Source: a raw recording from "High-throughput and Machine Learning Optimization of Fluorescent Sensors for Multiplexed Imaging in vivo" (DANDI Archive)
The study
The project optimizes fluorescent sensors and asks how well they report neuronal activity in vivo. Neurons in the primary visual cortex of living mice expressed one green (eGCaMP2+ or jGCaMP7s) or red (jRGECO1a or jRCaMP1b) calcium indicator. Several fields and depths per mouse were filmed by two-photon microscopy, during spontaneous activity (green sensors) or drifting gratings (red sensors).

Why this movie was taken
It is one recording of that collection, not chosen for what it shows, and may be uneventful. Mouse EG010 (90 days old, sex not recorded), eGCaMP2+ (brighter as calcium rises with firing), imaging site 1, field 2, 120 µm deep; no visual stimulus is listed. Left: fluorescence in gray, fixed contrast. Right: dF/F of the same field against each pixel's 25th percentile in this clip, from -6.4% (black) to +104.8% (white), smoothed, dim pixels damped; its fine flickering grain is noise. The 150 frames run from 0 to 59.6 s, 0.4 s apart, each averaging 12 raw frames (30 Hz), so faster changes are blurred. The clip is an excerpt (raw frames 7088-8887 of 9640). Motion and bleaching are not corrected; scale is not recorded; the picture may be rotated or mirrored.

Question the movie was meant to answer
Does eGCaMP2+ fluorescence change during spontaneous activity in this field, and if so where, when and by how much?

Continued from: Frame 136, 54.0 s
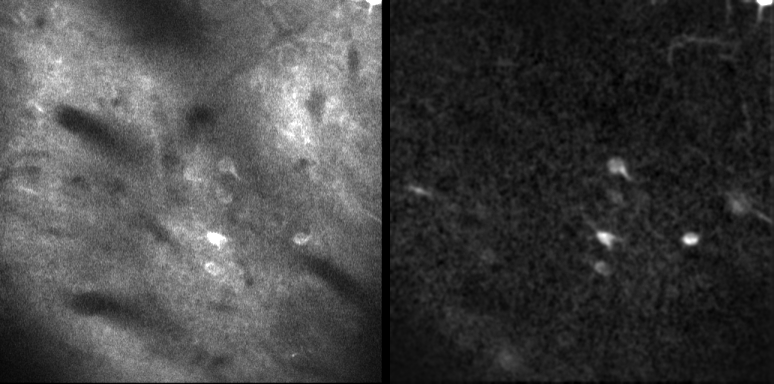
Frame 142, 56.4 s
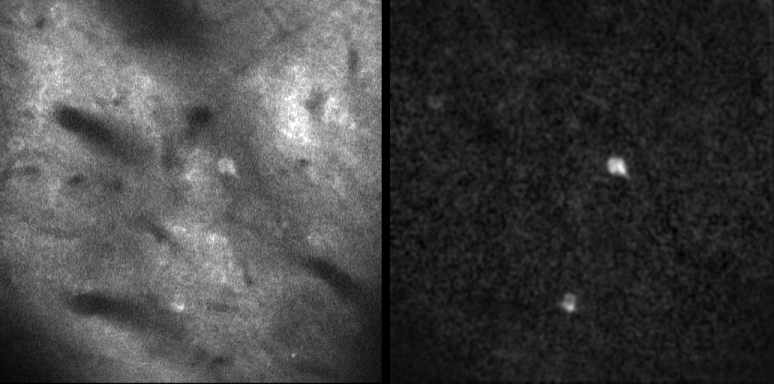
The bout at 54.0 s gives way to persistent firing in a few neurons, and the neuropil lifts again at 56.4 s. By 54.4 s the neuropil and most processes are dark and the cell above the oblique vessel is almost gone. The angular central neuron stays bright until 54.8 s and leaves only a trace at 55.6 s; the corner cell fades over the same period.

The neuron with the tapering dendrite brightens further after the bout, then dims at 55.2 s to a round soma without its dendrite. At 55.6 s both saturate (above about 105% dF/F) over flat neuropil, so this is a second burst, not slow clearance. A faint curved process lights up nearby at 54.4 and 55.6 s, perhaps its own. The dendrite's persistence through 56.4 s suggests some spiking continued, since thin processes usually clear quickly here.

At 56.4 s the neuropil rises by about 6%, as much as in the bout at 54.0 s, but recruits few cells: two touching somata near the lower vessel, the upper one ring-like and the lower brighter, are the only clear newcomers.

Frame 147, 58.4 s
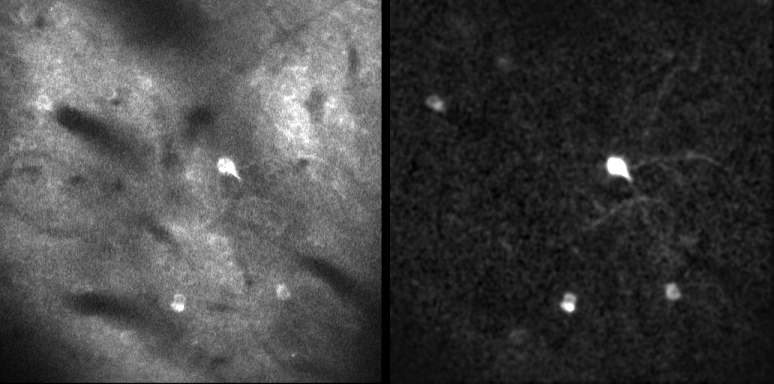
The neuropil rise at 56.4 s passes without drawing in many cells, and a similar rise follows two seconds later, with the tapering neuron in the lead and wider recruitment. By 56.8 s the neuropil is falling and this neuron and the paired cells near the lower vessel are dimming, while the corner cell flares alone, then fades by more than half at 57.2 s. The tapering neuron loses its dendritic signal first and its soma fades to a weak glow by 57.6 s, so its repeated spiking had probably stopped. A slight soma rise at 58.0 s may reflect a few new spikes.

At 58.4 s it saturates (above about 105% dF/F) over neuropil raised by about 6%, the same as at 56.4 s. The curved process that lit up with its previous burst glows again, with other thin branches, which strengthens the case that some are its own dendrites carrying back-propagating spikes, although a full connection is not visible. The paired lower-vessel cells rejoin more strongly, and somata near the upper and oblique vessels respond moderately. Equal neuropil rises with unequal recruitment suggest that similar broad input can engage very different numbers of local neurons.

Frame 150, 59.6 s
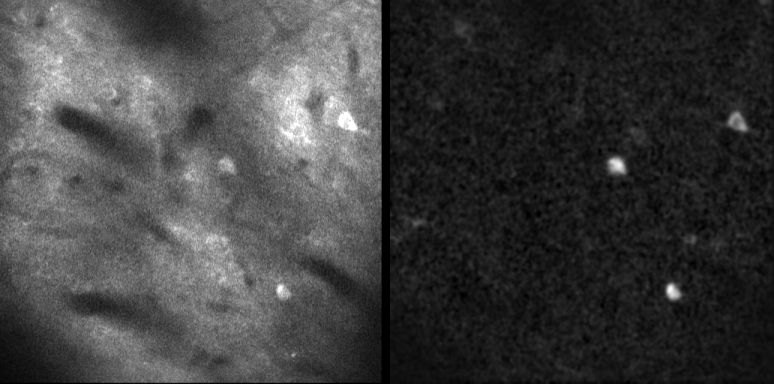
The bout at 58.4 s ends as a broad event but continues in individual neurons, and the network may be entering another bout as the clip closes. By 58.8 s the neuropil is near baseline and the curved process is dark, while the soma near the oblique vessel jumps from moderate to saturated (above about 105% dF/F) and one at the end of the upper vessel nearly saturates, probably from later spike bursts. The tapering neuron stays saturated with its proximal dendrite, then loses the dendrite and dims by 59.6 s, repeating its earlier decay. The paired signals near the lower vessel fade at different rates, the ring-like one first, as two separate cells would, and are gone by 59.2 s.

At 59.6 s the neuropil lifts by about 5% and a triangular soma beside the brightest patch lights up with a darker centre, consistent with nuclear exclusion. Its dF/F looks modest partly because its baseline is high.

Over this minute, eGCaMP2+ reports frequent, brief neuropil rises of about 4–17%, with strong transients in changing subsets of somata that usually clear within one to two seconds.

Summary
In superficial visual cortex, spiking and synaptic activity admit calcium, eGCaMP2+ brightens, and the signal dims as pumps and buffers clear the ion. Over this minute the network alternates between near silence (9.2, 31.2–32.0, 40.0–40.8, 48.0–49.2 s), isolated firing of single neurons, and about nineteen brief field-wide neuropil peaks of 5% dF/F or more. The largest come at 0.8, 11.2, 18.8, 32.8 and 41.6 s (11–17%); the others reach 5–9%, some in runs (24.8–30.0, 35.2–38.4 s). Each lasts about a second or less while a changing subset of somata flares, which fits shared input of unknown origin reaching neurons unequally. About two thirds of somatic transients peak while the neuropil is at least 5% up, a state that fills only a fifth of the time. Yet neurons also fire strongly over nearly flat neuropil, as at 21.6, 44.0 and 55.6 s. Dendrites that light up with strong somatic bursts, probably through back-propagating spikes, usually darken within 0.4 s, before the soma, consistent with faster clearance in thin processes. Somata mostly recover within one to two seconds; repeated bursts prolong some signals, as in the tapering neuron at 54.0–56.8 s. At 59.6 s several neurons are still glowing.

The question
Yes: eGCaMP2+ fluorescence changes repeatedly without a listed stimulus. The movie answers where and when clearly, but how much only partly. The largest changes are in scattered somata, about 45 of which show a clear transient, with smaller ones in dendrites and field-wide neuropil. Near-baseline fields at 0.0 and 19.6 s contrast with a saturated soma over flat neuropil at 21.6 s, a 5% neuropil rise with weak to moderate somata at 49.6 s, and three bright somata at 59.6 s. The strongest somata exceed the 105% display limit; one reaches at least about 195% in the fluorescence panel, which also clips. Neuropil peaks span 5–17%, and their unevenness across the field argues against a change in laser or detector gain. Other fields of the same mouse show peaks of similar size and number. Lateral motion stays within half a pixel; axial motion could still add to diffuse changes but hardly explains compact, recurring flares. Spike counts cannot be inferred.

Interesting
First, the upper-vessel and dark-spot neurons flare together at 0.8–1.2 and 18.8 s, yet apart later: the former alone at 28.0 and 41.6 s, the latter at 32.4–32.8 s with a different cell beside the vessel. They may share some input but are not a fixed pair. Confidence is low; test with longer recordings, shuffled event times and paired recordings.

Second, similar neuropil rises recruit very different numbers of neurons (30.0 against 25.2 s, 56.4 against 58.4 s), and the oblique-vessel soma fires both over flat neuropil (21.6, 43.2 s) and during rises (30.0, 38.4, 50.8 s). In mouse visual cortex, stimulus-independent neuropil signals are coherent over at least 200 µm, far more than signals between cells (PMC5519560). The dissociation is fairly certain, its cause is not. Tracking pupil and locomotion, with faster imaging and cell-type labelling, could separate arousal, local input and cell class.

Third, some somata show a darker centre early but fill evenly while dimming (35.6–37.2, 46.8–47.2 s). Nuclear calcium may decay more slowly if some indicator enters the nucleus. Confidence is low, because blur and axial shift could mimic this; compare nucleus-targeted and nucleus-excluded indicators with motion correction.

